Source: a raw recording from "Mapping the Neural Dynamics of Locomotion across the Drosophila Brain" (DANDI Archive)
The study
The authors image the whole brain of head-fixed adult female Drosophila by volumetric two-photon microscopy for 30 min while each fly walks or rests on a tracked ball, to ask where activity relates to starting to walk, forward speed and turning.

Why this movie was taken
It is one of many such recordings, not chosen for what it shows; spontaneous behaviour, no stimulus. The fly, 3-4 days old, expresses GCaMP6f in all neurons (nSyb-Gal4; brighter is more calcium). Dorsal up, optic lobes at the sides. Top left: raw fluorescence averaged through depth, not motion corrected, 1.97 µm pixels. Others: motion-corrected, high-pass filtered, z-scored, atlas-registered activity in anterior (top right), middle (bottom left) and posterior (bottom right) slabs, smoothed in space and over 3 frames. Fixed contrast; mottling is photon noise; single neurons are not resolved. The 80.33 s excerpt has 152 frames, 1.9 volumes per second. Ball tracking (2 s bins) shows movement at about 2-14, 20-24, 28-34, 36-40, 46-52, 54-66, 70-72 and 74-78 s, otherwise mostly rest; forward speed is highest (5.0 mm/s) at 6-8 s.

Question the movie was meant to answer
Does calcium activity change with walking or turning, and if so where and when?

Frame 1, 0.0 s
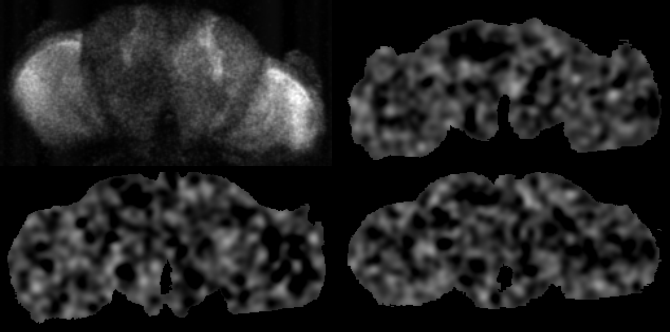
The fly's brain is a central brain flanked by two optic lobes, with the oesophagus passing through it as the dark midline gap. Optic lobe neurons process visual motion. From other work, the central complex handles heading and steering, the mushroom bodies associative memory, and the ventral regions around the oesophagus descending output to leg circuits in the nerve cord, which returns information about leg movement. When neurons fire, calcium enters and GCaMP6f brightens; it decays over a few hundred milliseconds or more, so at 1.9 volumes per second the signal reports pooled population activity rather than spikes. The experiment asks whether walking recruits a few motor regions or shifts the state of the whole brain, and whether turning makes the two sides differ.

The brain now appears to be in a low, uncoordinated state, consistent with the tracked rest before the bout at about 2 s. In the z-scored slabs no neuropil stands out and the hemispheres show no matching pattern; the patches are of the size expected from smoothed photon noise. In raw fluorescence, the bright optic lobes and paired dorsal streaks, probably mushroom body vertical lobes, reflect indicator amount, baseline calcium and optical access, so their left-right inequality is not evidence of lateralised activity.

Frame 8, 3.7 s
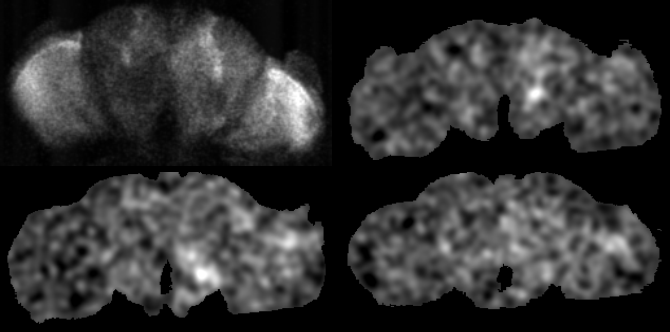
The brain is leaving its quiet state as movement begins: neurons across much of the central brain raise their calcium together, most strongly in ventral neuropil on one side of the oesophagus. Activity is still patchy at 2.1-2.7 s, then climbs from 3.2 to 3.7 s in all three slabs. The ventral focus spans the anterior and middle slabs, probably including premotor neuropil such as the vest or neighbouring regions. The optic lobe on that side, low at 1.1-2.1 s, recovers and gains a lateral hotspot, while the opposite lobe stays near its earlier level.

The rise follows movement onset at about 2 s, but 2 s behavioural bins, three-frame smoothing and slow GCaMP kinetics prevent deciding whether it drives walking or reports leg feedback. The broad part fits a state change. The one-sided part might reflect turning, because in the 2-4 s bin the fly turns at 125°/s with almost no forward walking (0.2 mm/s), though turn direction is not given. In other flies, some neuropil around the oesophagus becomes active before walk onset, and parts of the lateral accessory lobe and posterior slope respond to turning (PMC10168698). Residual brain motion is less likely, since raw fluorescence shows no clear shift.

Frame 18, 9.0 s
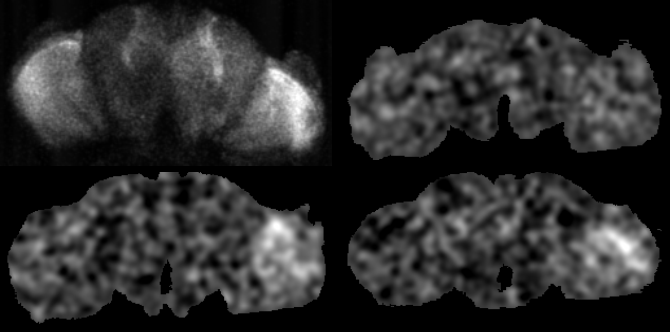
The walking brain passes through a sequence of activity states. The one-sided ventral focus of 3.7 s is largely gone by 4.8 s, so it probably marked a brief event such as a turn or a start-related command, not sustained walking. Posterior dorsolateral neuropil then rises on both sides, with foci clearest at 5.3-5.9 s; its position suggests superior protocerebrum or the mushroom body calyx region. By 6.4-7.4 s much of the central brain is active, including anterior dorsal regions on both sides and middle neuropil above the oesophagus. This overlaps the fastest walking, as expected if arousal or movement feedback recruits broad populations.

By 9.0 s the central brain has fallen back although walking continues. Between the 6-8 and 8-10 s bins forward speed drops from 5.0 to 1.4 mm/s and turning from 150 to 46°/s, so central activity probably follows how fast the fly moves or turns, not movement itself. One optic lobe outlasts it, peaking near 8.5 s, while its partner barely changes. In other flies of this dataset both lobes brighten with walking, similarly on the two sides and up to about half a second after the central brain. The delay is therefore ordinary, but the quiet partner is not; turning, weaker visual input, injury or poorer optical access on that side could explain it.

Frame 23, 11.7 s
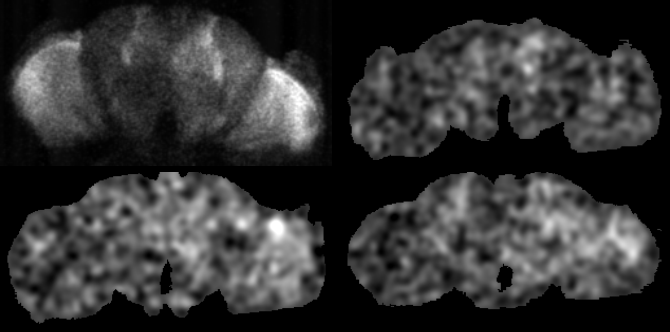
The brain enters a second wave of broad activity within the same walking bout, while the active optic lobe separates into parts with different time courses. That lobe's broad signal fades between 9.0 and 10.1 s, leaving a compact dorsomedial focus in the middle slab, which strengthens and persists to 11.7 s, and a narrow posterior band. A local group of visual neurons may be driven longer than its neighbours, though local tissue displacement could also leave a fixed spot.

The central brain stays low until about 10.1 s, then climbs over roughly 1.5 s in all three slabs. An anterior dorsal streak leads on the side of the active lobe by 11.2 s, probably near the mushroom body vertical lobe. By 11.7 s that side is stronger posteriorly, and its optic lobe partly refills, while the opposite lobe stays low. The fly is tracked as moving throughout, so this rise again fits changes within walking, perhaps in speed or turning, better than movement alone.

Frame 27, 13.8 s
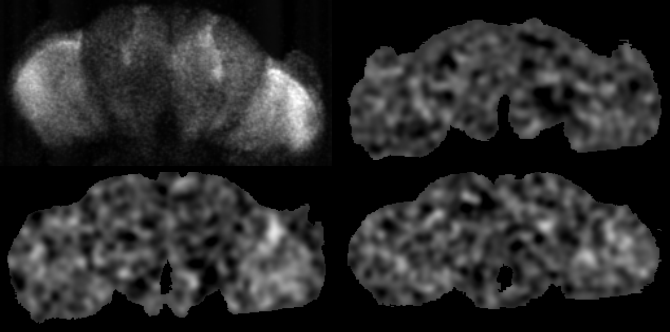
The central brain returns to low activity as the bout nears its tracked end at about 14 s, while one optic lobe declines later. Central activity is still broad at 12.2 s, falls sharply by 13.3 s, most on the active lobe's side, and is patchy by 13.8 s. In the 12-14 s bin the fly barely walks forward (0.3 mm/s) but still turns at 89°/s, so loss of forward drive or arousal would fit, though the 2 s bins and three-frame smoothing cannot show whether the fall precedes the stop.

The active optic lobe instead peaks around 12.2-12.8 s. Its dorsomedial focus lengthens ventrally into an oblique band along the medial part of the lobe by 13.3 s, then dims. Neighbouring visual neurons might be recruited in turn, though a band along a tissue border could also come from displacement. The opposite lobe rises only slightly.

At 13.8 s, small adjacent bright and dark patches in the posterior dorsal brain are probably noise or weak local activity, because raw midline structure has not clearly moved. The anterior dark patch beside the oesophagus is not clear evidence of inhibition.

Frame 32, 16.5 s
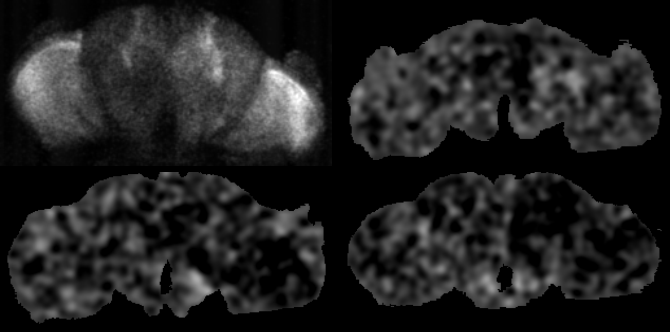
The fly's brain settles into rest after the bout ends at about 14 s, and the long-active optic lobe loses its signal in stages. Its broad activity fades first, in the middle slab by 14.9 s. The dorsomedial focus shrinks and dims through 15.4 s, and a lateral posterior patch lasts until about 16.0 s. Loss of walking-related or visual drive would fit, with slow calcium clearance adding to the delay. By 16.5 s the lobe is back near the level it held before the bout, so its darkness marks rest and needs no inhibition.

Ventral neuropil beside the oesophagus on that side instead brightens, from a small spot at 14.9-15.4 s to a wider patch at 16.5 s, when posterior ventral tissue also rises around the oesophagus. The fly is tracked as resting, yet the raw central brain shifts dorsoventrally by about 2-3 µm at 16.5 s. A proboscis or swallowing movement might cause both, as might grooming or posture; in other flies grooming adds only small local activity, unlike walking (PMC6395010). The posterior dorsal brain on the same side darkens over about a second up to the midline, also to near its level before the bout. The shift may sharpen that edge.

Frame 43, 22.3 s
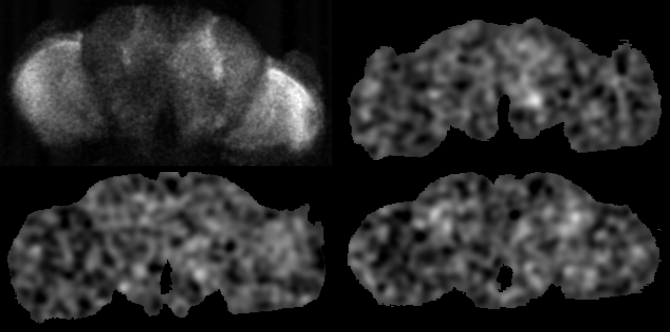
The fly's brain rests quietly, then becomes broadly active again as a new bout begins. The ventral patch of 16.5 s is gone by 17.6 s, so it was brief. Central activity stays low to 20.2 s. A compact posterior hotspot interrupts it in the previously quieter optic lobe at 18.1-18.6 s and largely fades by 19.2 s. A fainter hotspot appeared at the same place at 1.6-2.1 s, so a small group of visual neurons probably fires there repeatedly while the fly is quiet.

Movement is tracked from about 20 s, but the wide rise appears only at 21.3-22.3 s, as turning climbs from 35°/s in the 20-22 s bin to 124°/s in the next; timing is again too coarse to separate drive from feedback. Posterior dorsolateral neuropil brightens on both sides, as near 5.3 s, so it may be a recurring part of the walking state. A focus beside the oesophagus in the anterior slab, perhaps lateral accessory or antennal lobe, is one-sided and might reflect turning. The optic lobe on that side refills while its partner stays flat, as in the first bout, which suggests a lasting difference between the lobes more than a response to this turn.

The posterior dorsal region on that side stays dark through rest and fills during walking, as expected if its resting activity lies below the recording's average.

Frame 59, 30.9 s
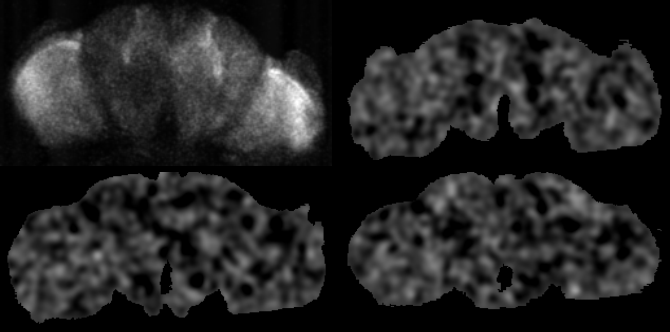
The fly's brain peaks at the end of the short bout, drops into rest, then makes a smaller wave as the next bout begins. By 23.9 s dorsal neuropil is high on both sides in all three slabs, and the optic lobe that was refilling at 22.3 s strengthens. Paired anterior foci, probably near the mushroom body vertical lobes or superior medial protocerebrum, reach their strongest so far at 24.5 s, just after the tracked stop near 24 s. Smoothing may explain part of this, or arousal or slow residual walking (0.5 mm/s at 24-26 s) may continue; a small brain shift at 24.5 s may exaggerate the foci.

By 26.6 s only a posterior dorsal focus on that side stands out, while ventral neuropil there falls to about its resting level and the lobe dims.

The next bout, from about 28 s, recruits the central brain within about half a second: all three slabs rise on both sides at 28.2-28.7 s, to about half the earlier peak, and the same lobe brightens by 28.7 s. This wave lasts little over a second. By 30.9 s the brain is quiet although the fly is tracked as moving; forward speed drops from 1.9 mm/s in the 28-30 s bin to -0.3 in the next while turning rises, so forward walking probably matters more than movement alone.

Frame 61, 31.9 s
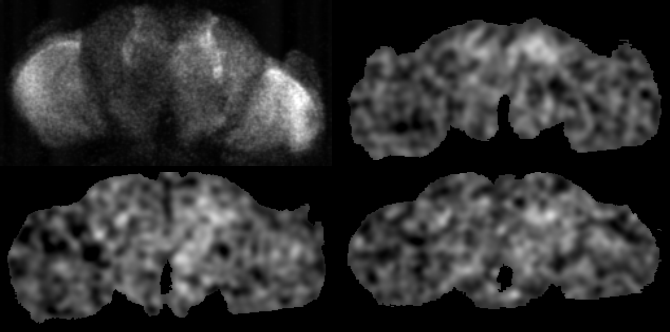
The fly's central brain switches on a second broad wave within the same bout, rising within roughly one second after about a second of quiet. At 31.4 s the rise is modest, clearest in middle-slab neuropil above and beside the oesophagus; by 31.9 s all three slabs are higher. Anterior dorsal neuropil rises on both sides, again probably near the mushroom body vertical lobes or superior medial protocerebrum, but more strongly on one. On that side, a middle-slab band runs from beside the oesophagus toward dorsal neuropil, and posterior dorsal tissue brightens. The adjacent optic lobe rises modestly while its partner stays low and nearly unchanged.

As at 11.7 s, broad activity returns during tracked movement, perhaps with a change in speed, turning or arousal. The paired dorsal streaks seen in raw fluorescence also brighten by 31.9 s without clearly moving. This is what GCaMP6f would show if the mushroom body lobes themselves became active, and it makes displacement an unlikely cause of the wave.

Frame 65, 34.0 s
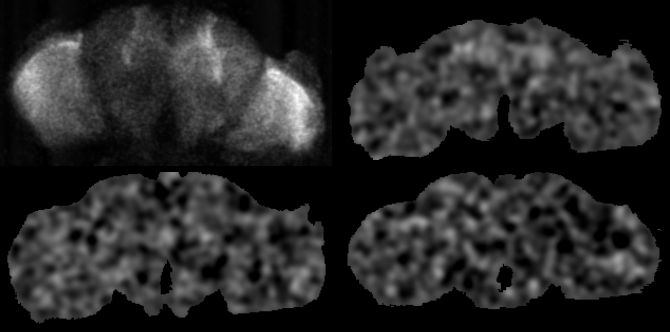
The fly's central brain completes its second-long burst and falls back before the optic lobe does, as it did near the end of the first bout. Activity peaks at about 32.5 s, with anterior dorsal neuropil now more evenly matched across the two sides. In the middle slab, the band beside the oesophagus weakens ventrally while its dorsal part strengthens, and posterior dorsolateral foci appear on both sides. By 33.0 s most of this has dropped, and by 33.5-34.0 s the central brain is low and patchy.

The optic lobe on the more active side brightens laterally at 32.5-33.0 s, then fades to a small posterior patch, while its partner recovers from its low level. This lag could reflect visual or motor input from a turn, or slower local calcium clearance.

The drop comes close to the tracked stop near 34 s, so falling speed or arousal probably contributes, but 2 s bins cannot show which came first. Dark posterior patches on the more active side may be filter undershoot.

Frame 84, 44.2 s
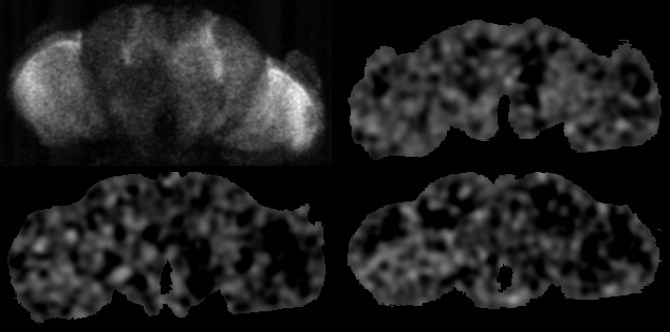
The fly's brain makes one brief, broad wave in the short bout at about 36-40 s and otherwise stays in its low state. At 35.6-36.2 s, during rest and the first moments of the bout, the central brain on the side more active in the last burst sits at its resting level in all three slabs. Central neuropil then rises on both sides of the oesophagus from 37.2 s, peaks at 37.8 s in all three slabs, and is gone by 38.8 s. The climb from rest is nearly as large as that of the burst at 32.5 s, though shorter. The optic lobe on that side climbs from its low only to about average. The wave falls in the bin with the most movement (1.2 mm/s, turning 75°/s at 36-38 s) and is over as the fly slows to 0.4 mm/s and 17°/s, so activity again follows how vigorously the fly moves.

From 41.0 to 44.2 s no coordinated pattern appears, as expected at rest. The optic lobe on the previously active side returns to the level it held before the first bout, most clearly in the middle and posterior slabs. This is probably its resting state, set by little visual or arousal drive, so neither drift nor filter undershoot is needed. The raw anatomy barely changes.

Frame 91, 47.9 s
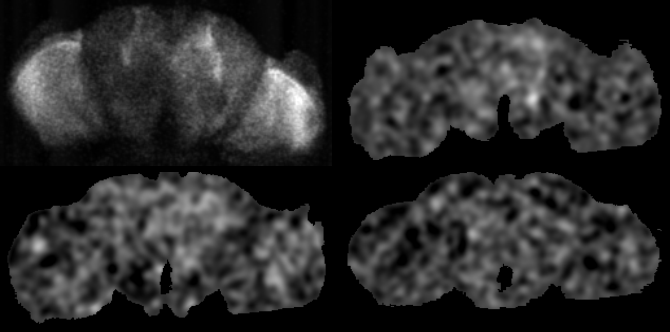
The fly's brain moves from rest back into broad activity as a new bout starts at about 46 s. During the last seconds of rest, the optic lobe that was already low stays at its lowest level, and adjacent posterior dorsolateral neuropil is also low by 45.8 s. Central activity is still low at 46.8 s, rises weakly at 47.3 s, then climbs sharply by 47.9 s in the anterior and middle slabs, with a weaker posterior rise. The anterior rise is strongest on the low lobe's side, in a streak from dorsal neuropil to a focus beside the oesophagus. The middle slab brightens above the oesophagus on both sides. In the 46-48 s bin the fly turns at 49°/s and drifts slightly backward (-0.5 mm/s), so the bout may begin with a turn or backward step.

The low lobe refills over the same second, most clearly in its middle slab. In other work, walking raises the resting activity and response gain of fly motion-sensitive neurons, and octopamine mimics this (PMC3810598); a similar arousal signal could explain the shared timing here. Recovery this fast makes slow drift alone an unlikely cause of the low level, which is close to that before the first bout and is probably the lobe's resting state.

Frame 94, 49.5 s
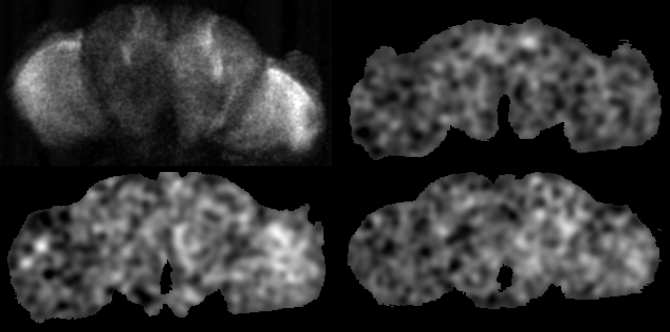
The fly's brain moves from a central burst to one dominated by the optic lobe that was low at rest, a lag also seen in earlier bouts. Middle-slab neuropil above the oesophagus peaks near 48.4 s, when posterior dorsolateral foci again appear on both sides, then becomes patchier. The one-sided anterior streak fades by 48.9 s, leaving paired dorsal foci. This is fast movement: 3.2 mm/s and 135°/s in the 48-50 s bin.

The lobe gains a strong middle-slab patch within about half a second, at 48.4 s; by 49.5 s its activity is broader, and posterior tissue on that side is raised from the central brain into the lobe. The opposite lobe stays low posteriorly until a partial recovery at 49.5 s. In other flies of this dataset the two lobes rise about equally when the fly walks, and here the same lobe has led in every bout, so a fixed weakness of its partner is likelier than a fresh turn-related drive; turning could still add to it.

A curved middle-slab band beside the oesophagus, clearest at 49.5 s, could be a neuropil border or local activity; the small shift of the raw brain then is about 1 µm or less.

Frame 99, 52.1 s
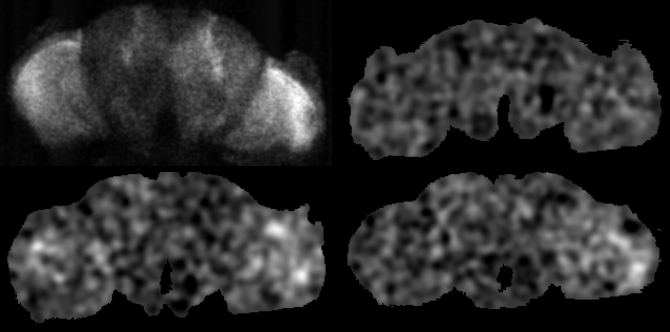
The fly's brain recruits neurons on one side of the oesophagus for about a second, then its central activity collapses near the bout's tracked end at about 52 s. The curved middle-slab band strengthens at 50.0 s. By 50.5 s it is a broader, more ventral focus, with matching anterior activity on that side, before weakening at 51.1 s and vanishing by 51.6 s. Its spread across slabs makes real activity likely. It probably includes the lateral accessory lobe or vest. In other work, steering-related descending neurons linked to lateral accessory lobe networks are more active on the side toward which the fly turns (PMC12279373). The fly turns at 123°/s in the 50-52 s bin, so a turn-related signal is plausible here, though direction is unknown.

The optic lobe on the same side stays strong to about 51.6 s in the middle slab, then shrinks to separate foci, outlasting central activity again. Its partner stays low posteriorly through 52.1 s and recovers only in the middle slab, by changes too small to show the end of an asymmetric drive. Dark spots beside the oesophagus do not establish indeed any inhibition, since central neuropil returns there to about its resting level.

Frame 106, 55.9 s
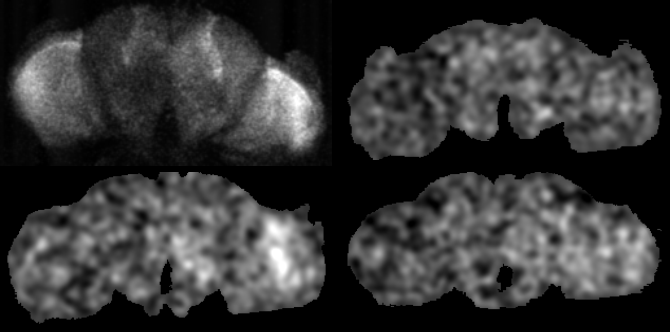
The fly's brain goes from rest into a new bout (tracked from about 54 s) by recruiting mainly one side, the same side as at 50.5 s. The leftover optic lobe foci there fade by 54.3 s, when the central brain is still low. At 54.8 s neuropil dorsal and ventral to the oesophagus on that side rises together in the anterior and middle slabs, with a weaker posterior dorsolateral streak. By 55.3 s activity covers much of that side in all three slabs. The optic lobe also strengthens sharply, and by 55.9 s a strong band runs dorsoventrally along its medial part, possibly lobula complex, while anterior central activity evens out across the midline.

The opposite lobe dips slightly at 54.8 s and is back above its resting level by 55.9 s, so it does not darken as its partner brightens. The start is the most vigorous turning so far (164°/s, with 2.9 mm/s forward). The brief one-sided lead of the central brain might therefore reflect a turn, whereas the lobe difference has accompanied every bout and is probably a standing feature of this fly.

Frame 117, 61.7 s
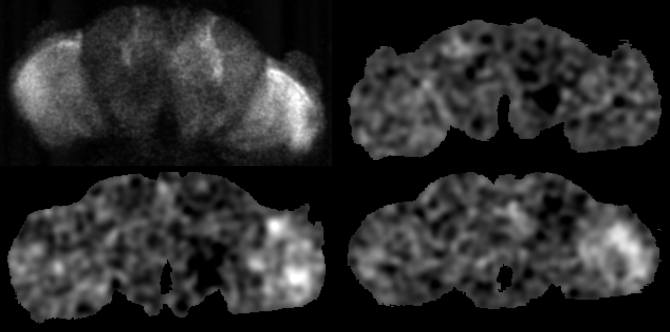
The fly's optic lobe stays active while the central brain makes another wave and then collapses, with the fly still moving. The lobe that strengthened at 55.9 s stays high for nearly 6 s, and its posterior activity gathers from a broad spread at 56.9 s into a lateral arc by 59.6-60.6 s, perhaps in medulla or lobula plate, then broadens by 61.7 s. This persistence and changing pattern fit continuing visual or motor-related drive better than slow local calcium clearance.

Posterior dorsolateral neuropil rises on both sides at 57.5-58.0 s, far more on the active lobe's side; anterior dorsal neuropil there follows at 58.5 s, and the wave peaks near 59.1 s. A focus beside the oesophagus on that side lasts to about 60.1 s.

By 61.7 s central neuropil on that side has fallen in all three slabs to about its resting level, and further in spots beside the oesophagus, while the opposite lobe hardly changes. Forward speed drops from 3.0 to 1.4 mm/s and turning from 112 to 65°/s between the 58-60 and 60-62 s bins, so slowing probably removes the central drive. Added inhibition or filter undershoot could deepen the spots; the raw brain shifts by 1-2 µm at 60.6 s but has mostly returned by 61.7 s.

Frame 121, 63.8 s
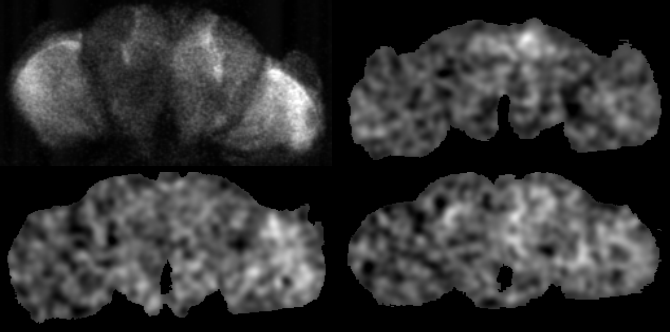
The fly's central brain comes out of its low state into another wave, still within the same walking bout, and the active optic lobe dips and recovers just behind it. The deficit beside the oesophagus persists at 62.2 s and shrinks by 62.8 s; its posterior dorsal part becomes a dark band that mostly fills by 63.3 s. By 63.8 s anterior dorsal neuropil is high near the midline, strongest on the formerly low side, and posterior central neuropil rises across that side.

The lobe's strong foci dim by 62.8 s, about half a second after the central low, and its signal climbs again by 63.8 s in a more diffuse pattern. It therefore follows the central brain with a short delay, as in other flies of this dataset; the opposite lobe shows no clear change. The fly moves more slowly at 60-64 s (1.1-1.4 mm/s, 65-81°/s) than before, so the dip probably tracks slower movement and the new wave probably tracks renewed speed.

Most of the deficit returns central neuropil to its resting level. Spots beside the oesophagus go lower for about a second, where undershoot after the wave or brief inhibition remains possible. The raw brain moves by about 1 µm or less at 63.8 s.

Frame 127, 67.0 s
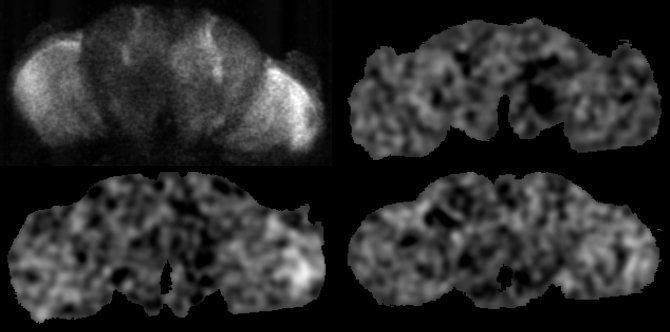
The fly's central brain finishes its wave and shuts down around the tracked stop near 66 s, while the optic lobe on the more active side again outlasts it. Neuropil above the oesophagus in the middle slab peaks at about 64.9 s, when posterior dorsal tissue is still strong on that side and a compact focus appears near the midline. Anterior ventral activity fades by 65.4 s, and by 66.5-67.0 s much of the central brain is below average. The wave coincides with renewed speed, 3.0 mm/s and 134°/s in the 64-66 s bin.

The optic lobe's middle-slab activity grows from its level at 63.8 s, peaks near 65.4-66.0 s, then contracts laterally. The opposite lobe also brightens posteriorly, a little later, by 66.0-66.5 s. Both lobes therefore trail the central brain, one much more weakly, which fits a shared walking-related drive and does not need an opposing, turn-related one.

The anterior deficit beside the oesophagus returns where it lay at 61.7 s and grows from 65.4 to 67.0 s. A similar patch followed the first bout at 14.4-14.9 s, so loss of premotor activity after a wave, possibly deepened by filter undershoot, is likely; inhibition is not shown. A narrow posterior dark cleft with a bright edge, on the opposite side, could be displacement.

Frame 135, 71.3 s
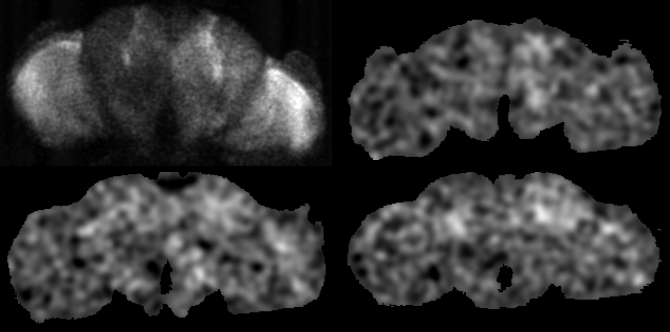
The fly's brain passes through about 4 s of rest, then enters another broad active state as the bout tracked from about 70 s begins. The formerly active optic lobe loses its last foci and by 69.2-69.7 s sinks below average in its middle and posterior slabs, toward its usual resting level. The anterior deficit beside the oesophagus is largely gone by 68.6 s. In the opposite lobe a compact posterior hotspot appears at 68.6-69.2 s, at the same place as at 1.6-2.1 and 18.1-18.6 s. Its return to one spot favours a small group of spontaneously active visual neurons, although the raw central brain also shifts by 1-2 µm at 68.6 s. Dorsal central neuropil on the hotspot's side rises at the same time.

Middle-slab ventral neuropil on the low lobe's side brightens at 68.6 s, before tracked movement, and is strong again at 70.8 s. This could be preparation, grooming or posture; in other flies some regions around the oesophagus become active before walking (PMC10168698). By 71.3 s dorsal neuropil rises in all slabs, with posterior dorsolateral foci on both sides, and the low lobe refills. Its partner dims anteriorly but brightens slightly posteriorly, so the lobes show no consistent opposition. The dark dorsal midline edge is probably displacement.

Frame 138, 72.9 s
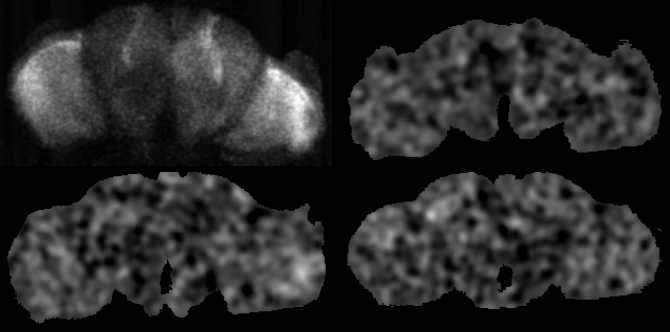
The fly's brain ends its short burst around the tracked stop near 72 s, and the central brain again shuts down before the optic lobe. Central activity is still broad at 71.8 s, when the paired posterior dorsolateral foci persist and the oesophagus-side activity weakens ventrally. It falls in all three slabs by 72.4 s and is patchy or below average by 72.9 s, apart from a small posterior dorsolateral focus opposite the active lobe. So steep a fall suggests that arousal or movement drive ends, rather than calcium merely clearing slowly.

The refilled lobe instead forms a lateral middle-slab band by 71.8 s, holds nearly the same strength at 72.4 s while spreading, and then contracts laterally. It trails the central brain by about half a second, as lobes do in other flies of this dataset, so visual or motor-related input may last slightly longer there or local calcium may clear more slowly. The opposite lobe hardly changes.

The dark dorsal midline edge fills by 72.4 s while a new dark notch appears at the central brain–lobe border by 72.9 s; both could reflect displacement around stopping.

